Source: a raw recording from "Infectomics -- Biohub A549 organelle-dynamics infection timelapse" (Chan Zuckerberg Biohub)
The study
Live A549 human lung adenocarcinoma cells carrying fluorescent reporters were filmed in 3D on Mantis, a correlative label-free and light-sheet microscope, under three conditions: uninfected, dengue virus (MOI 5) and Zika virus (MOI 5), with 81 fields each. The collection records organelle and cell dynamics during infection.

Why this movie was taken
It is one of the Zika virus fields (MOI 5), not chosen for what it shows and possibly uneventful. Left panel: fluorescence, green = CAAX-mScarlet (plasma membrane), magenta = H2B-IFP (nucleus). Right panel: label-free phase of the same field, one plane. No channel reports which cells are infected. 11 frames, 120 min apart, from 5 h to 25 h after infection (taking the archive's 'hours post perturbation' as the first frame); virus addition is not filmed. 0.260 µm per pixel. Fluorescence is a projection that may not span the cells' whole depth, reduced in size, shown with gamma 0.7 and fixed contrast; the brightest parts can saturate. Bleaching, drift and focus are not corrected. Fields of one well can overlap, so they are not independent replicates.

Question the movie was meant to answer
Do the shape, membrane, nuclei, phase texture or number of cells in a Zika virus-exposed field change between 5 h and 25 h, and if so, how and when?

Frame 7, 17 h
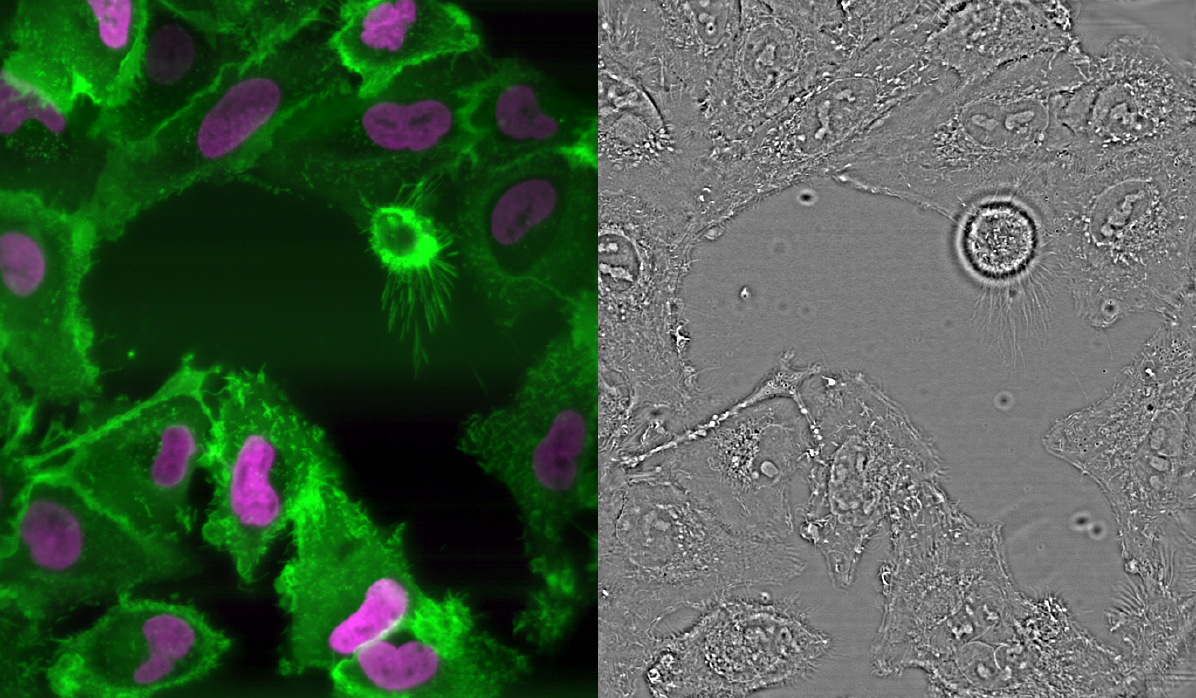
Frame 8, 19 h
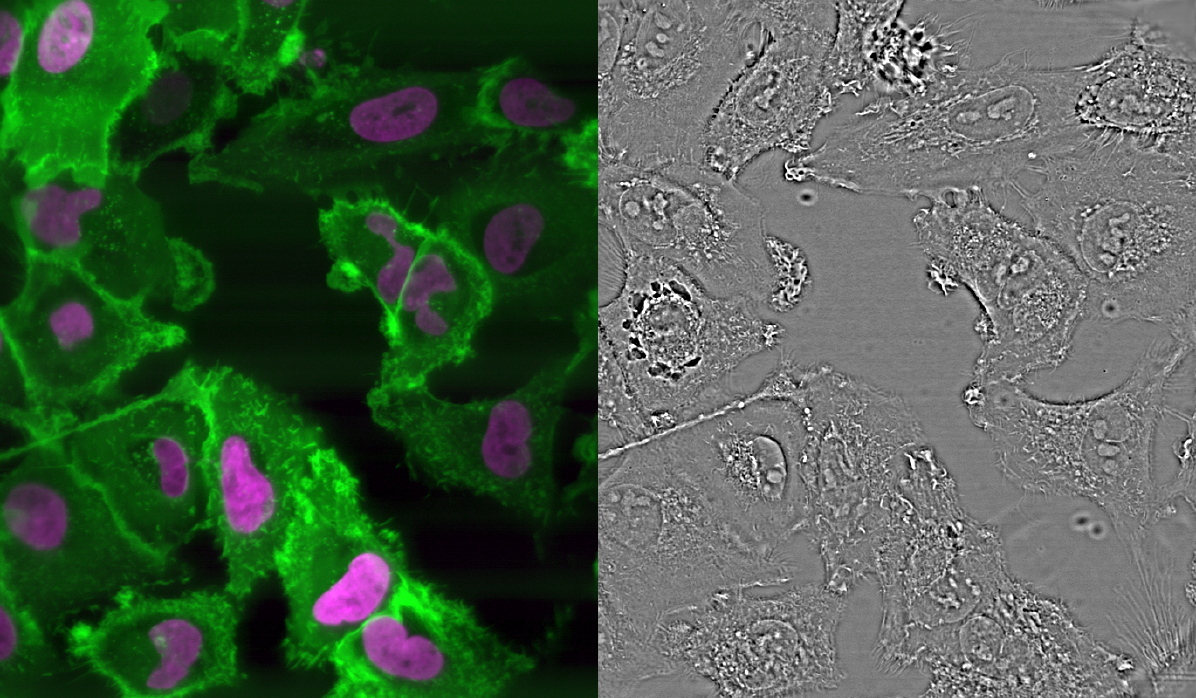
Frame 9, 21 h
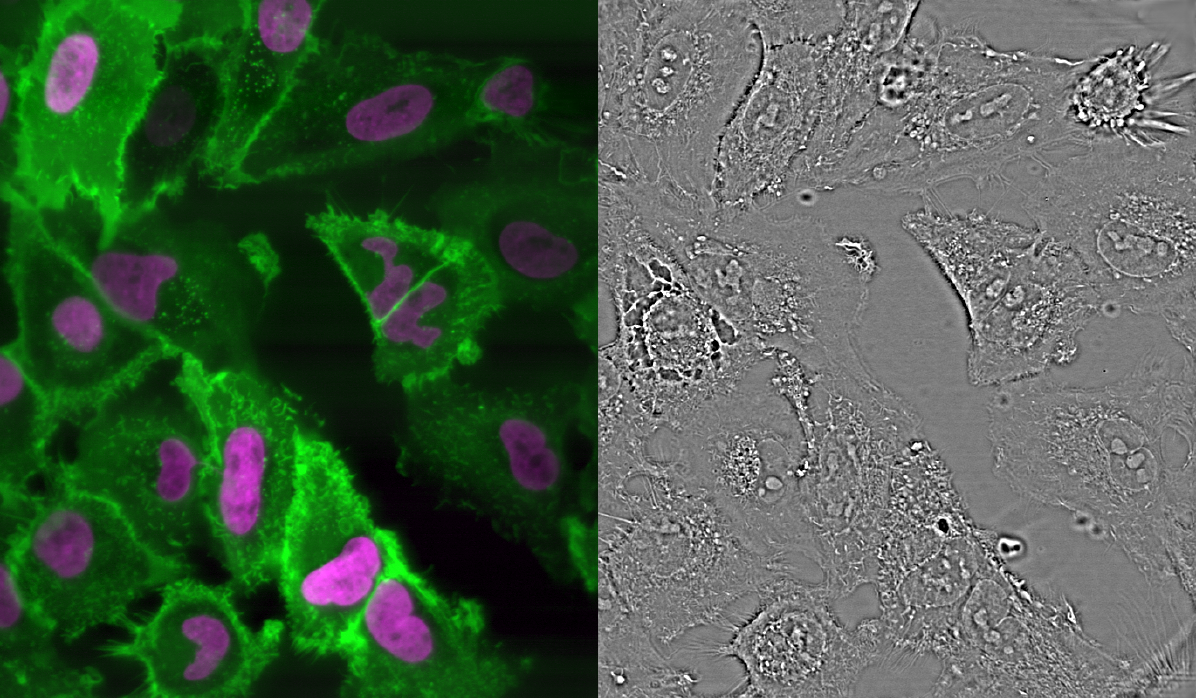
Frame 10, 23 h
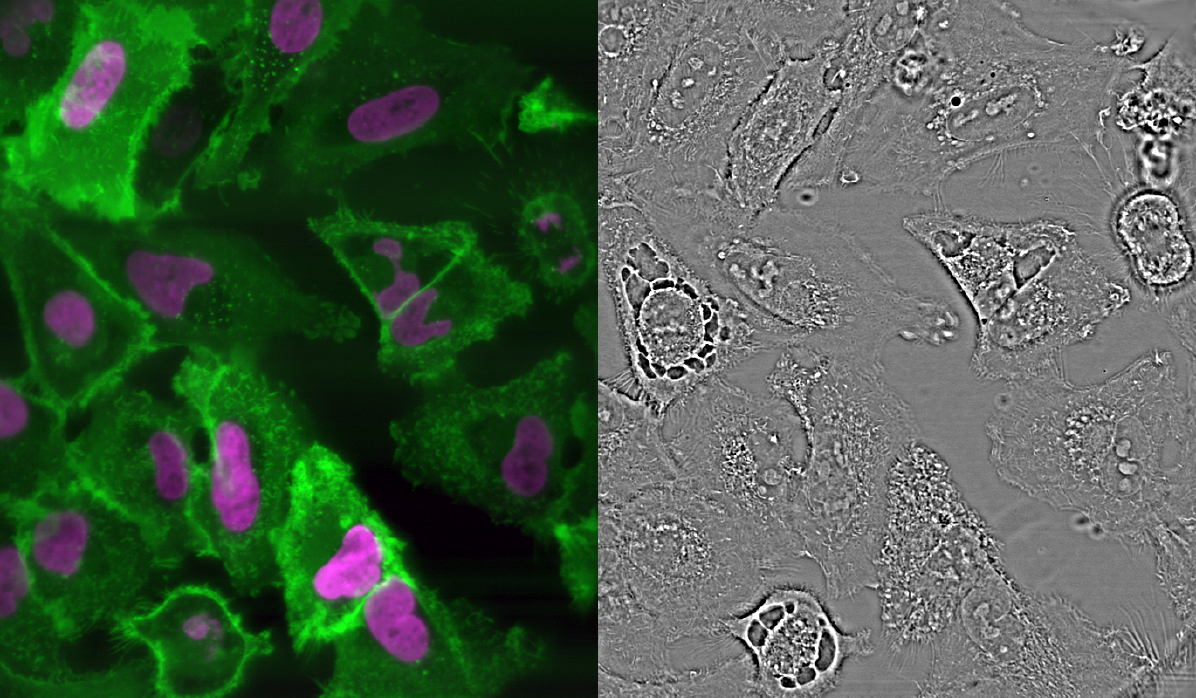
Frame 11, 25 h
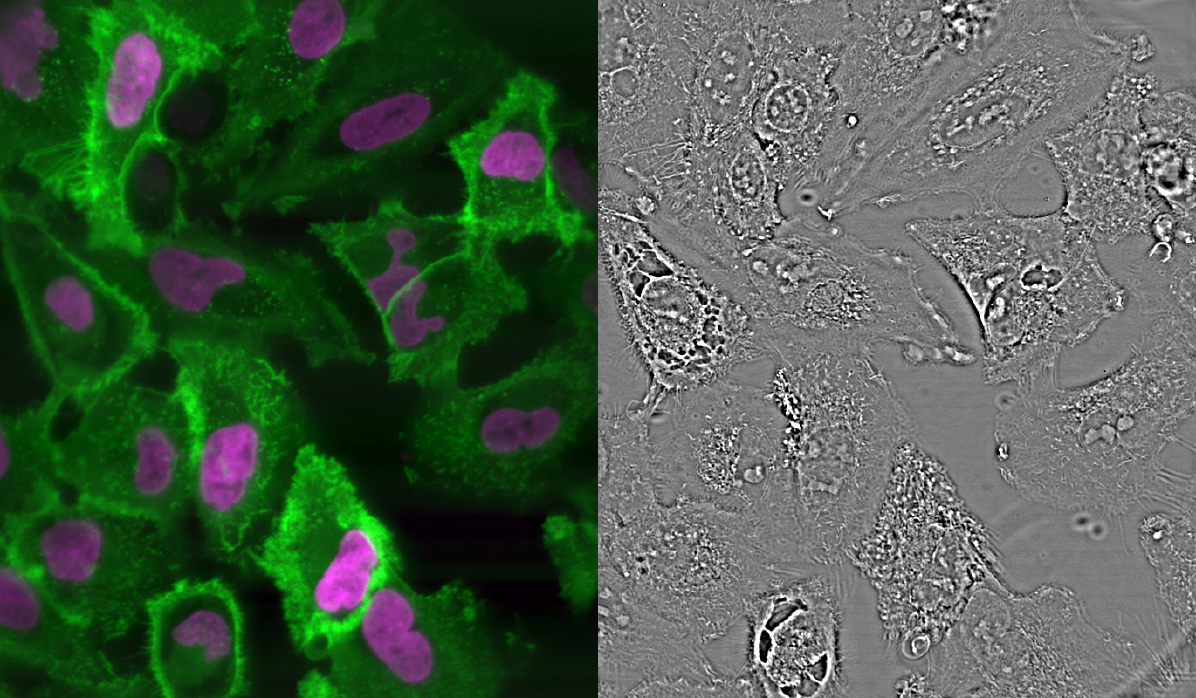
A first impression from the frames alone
Patchy late vacuolation that remodels instead of ending in death. Seen: phase-dark bodies ring one nucleus at 19 h and become large smooth compartments at 23 h. The lowest cell gains large vacuoles by 23 h, and the lobed pair gains smaller ones. By 25 h the ringed cell has one large vacuole plus many smaller ones, the pair's have shrunk, and the nuclei remain continuous. CAAX-mScarlet does not clearly line the compartments. Known: Zika virus drives ER-derived vacuolation and paraptosis-like death in other cells (PMC6971992). Inference: if virus is the cause, these A549 cells may pass through a tolerated, partly reversible vacuole stage. Osmotic, phototoxic or endolysosomal stress could do the same, and no reporter marks infection.

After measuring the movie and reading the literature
Zika-exposed lung cells form shifting fluid vacuoles
Between 19 and 25 hours after Zika virus was added, about six of some 42 lung cancer cells in three films developed clear compartments, mostly around the nucleus, that changed shape without killing the cell before filming stopped.

What cannot be tested comes first: nothing marks infected cells or the ER, each condition is one well, and the film ends at 25 h. Cause, identity and final fate of the compartments are therefore inferred.

What is seen: late in this Zika-exposed field about four cells gain smooth, phase-dark compartments with bright rims. In one, small bodies encircle the nucleus at 19 h, are packed into a ring by 23 h, and at 25 h form one larger and many small chambers. Their area rises from 90 to 162 µm², so this cell remodels and does not recover. The lowest cell is granular at 21 h and holds several compartments by 23 h; its H2B is then dim and patchy, so an unaltered nucleus is not shown. Whether the compartments of the sister cells shrink is undetermined, since two detectors disagree.

The change recurs in one of two other Zika fields. In all, about 6 of 42 cells in three Zika fields and 0 of 59 in two uninfected fields and one dengue field show it. This favours a link to infection (about 65%), but the control fields are denser. The sparsest Zika field has none, so low density alone is not enough.

The first reader proposed a tolerated, partly reversible stage. None of about six vacuolated cells died, but they were followed for only 2-6 h. One of six lost a large chamber between 23 and 25 h; phase is a single plane, so it may have moved out of focus. At least five cells in two Zika fields died without large vacuoles in the frame before. I first took this as a separation of death from vacuolation. It is not: with 14% of cells vacuolated, chance alone gives this about 47% of the time. One retracting cell in the main movie remains ambiguous. Remodelling is supported; tolerance is undecided and later death quite possible.

Position around a granular perinuclear mass suits dilated ER, but endolysosomal swelling is open, and absence of CAAX lining in a projection says little.

No paper accompanies the record. The nearest work opened, PMC6971992, reports Zika-driven ER vacuolation ending in paraptosis-like death; myoblasts vacuolate too, and A549 cells show ER stress and delayed apoptosis. What is left is a label-free A549 time course and one possible reversal. Monel et al. 2017 could not be opened, so even that may be known. Next: score all 243 fields blind, film longer and more often through depth, with ER and LAMP1 reporters and viral antigen staining.

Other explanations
Early stage of paraptosis-like death (about 50% as eventual fate; compatible with the best explanation). For: known sequence in other cells. Against: 0 of 6 died, but only over 2-6 h.
Endolysosomal or macropinocytic vacuoles (about 25%). For: smooth, low-phase, remodelling; no marker. Against: no CAAX lining seen, weak test.
Osmotic, light, well or density effect (about 25%). For: one well per condition, lower density in Zika fields. Against: same imaging, 0 of 3 non-Zika fields; patchy within a field; absent from the sparsest Zika field.
Convoluted membranes (5-10%). For: JEV gives dark perinuclear ovals in live phase images at 24 h. Against: here sharply rimmed and polygonal; JEV ovals were uneven in brightness.
Gap, thin region or focus change: under 5% for the ringed and lowest cells, about 20% for the 003005 chamber, so even the single reversal is not secure.

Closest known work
Nearest opened: PMC6971992, review reporting from Monel et al. 2017 that time-lapse and electron microscopy showed extensive ER-derived vacuoles in Zika-infected cells ending in paraptosis-like death. Same: virus and vacuole look. Left as new: a label-free A549 time course with onset at 19-23 h, and one possible reversal.
PMC5470047 (Monel et al. 2017; requested, not in the open collection; NOT read): closest primary source; A549 or vacuole reversal may be there, so novelty is unsettled.
PMC7508361 (opened): Zika in human myoblasts, strong vacuolation at 48 h, TUNEL negative; fixed cells, later.
PMC8038490, PMC8835863 (opened by passage): Zika in A549, ER stress at 24 h, delayed apoptosis near 48 h; passages returned do not describe A549 vacuoles.
PMC11496782 (opened by passage): live phase of JEV in Vero cells, dark perinuclear ovals with NS3/ER signals; other virus, cell and structure.
PMC5342458 (opened by passage): review of transient and irreversible vacuolation, including dengue and West Nile.
PMC11581322 (opening of abstract only): transient vacuolation by BK polyomavirus.

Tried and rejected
Separation of death from vacuolation: 5 of 5 traceable deaths were non-vacuolated, but chance gives this about 47% of the time; claim withdrawn.
Whole-field dark-patch score: marks dying cells and edges and rises late in dengue, in vacuole-free Zika 005007 and in uninfected 004007 (16 to 105 µm² from 23 to 25 h), so not used as a vacuole measure.
Flood area of the 003005 chamber: leaked into background, no usable number; its width, roughly 10-15 µm, is by eye.
CAAX lining: a few grey levels either way, inconclusive.
Shrinkage in the pair: detectors disagree.
Low density as sole cause: sparsest Zika field has none.
Artefacts: phase is one plane, not a projection or average, so the sharp dark bodies cannot come from projection; neighbours in the same frames are normal, so not global defocus. A single plane can, however, make compartments seem to shrink or vanish when they move in z, so the reversal and all area changes could be partly sectioning. The fluorescence projection could hide CAAX lining. Frames are 2 h apart, so events between them are lost. The opened fields are an excerpt of 81 per condition.

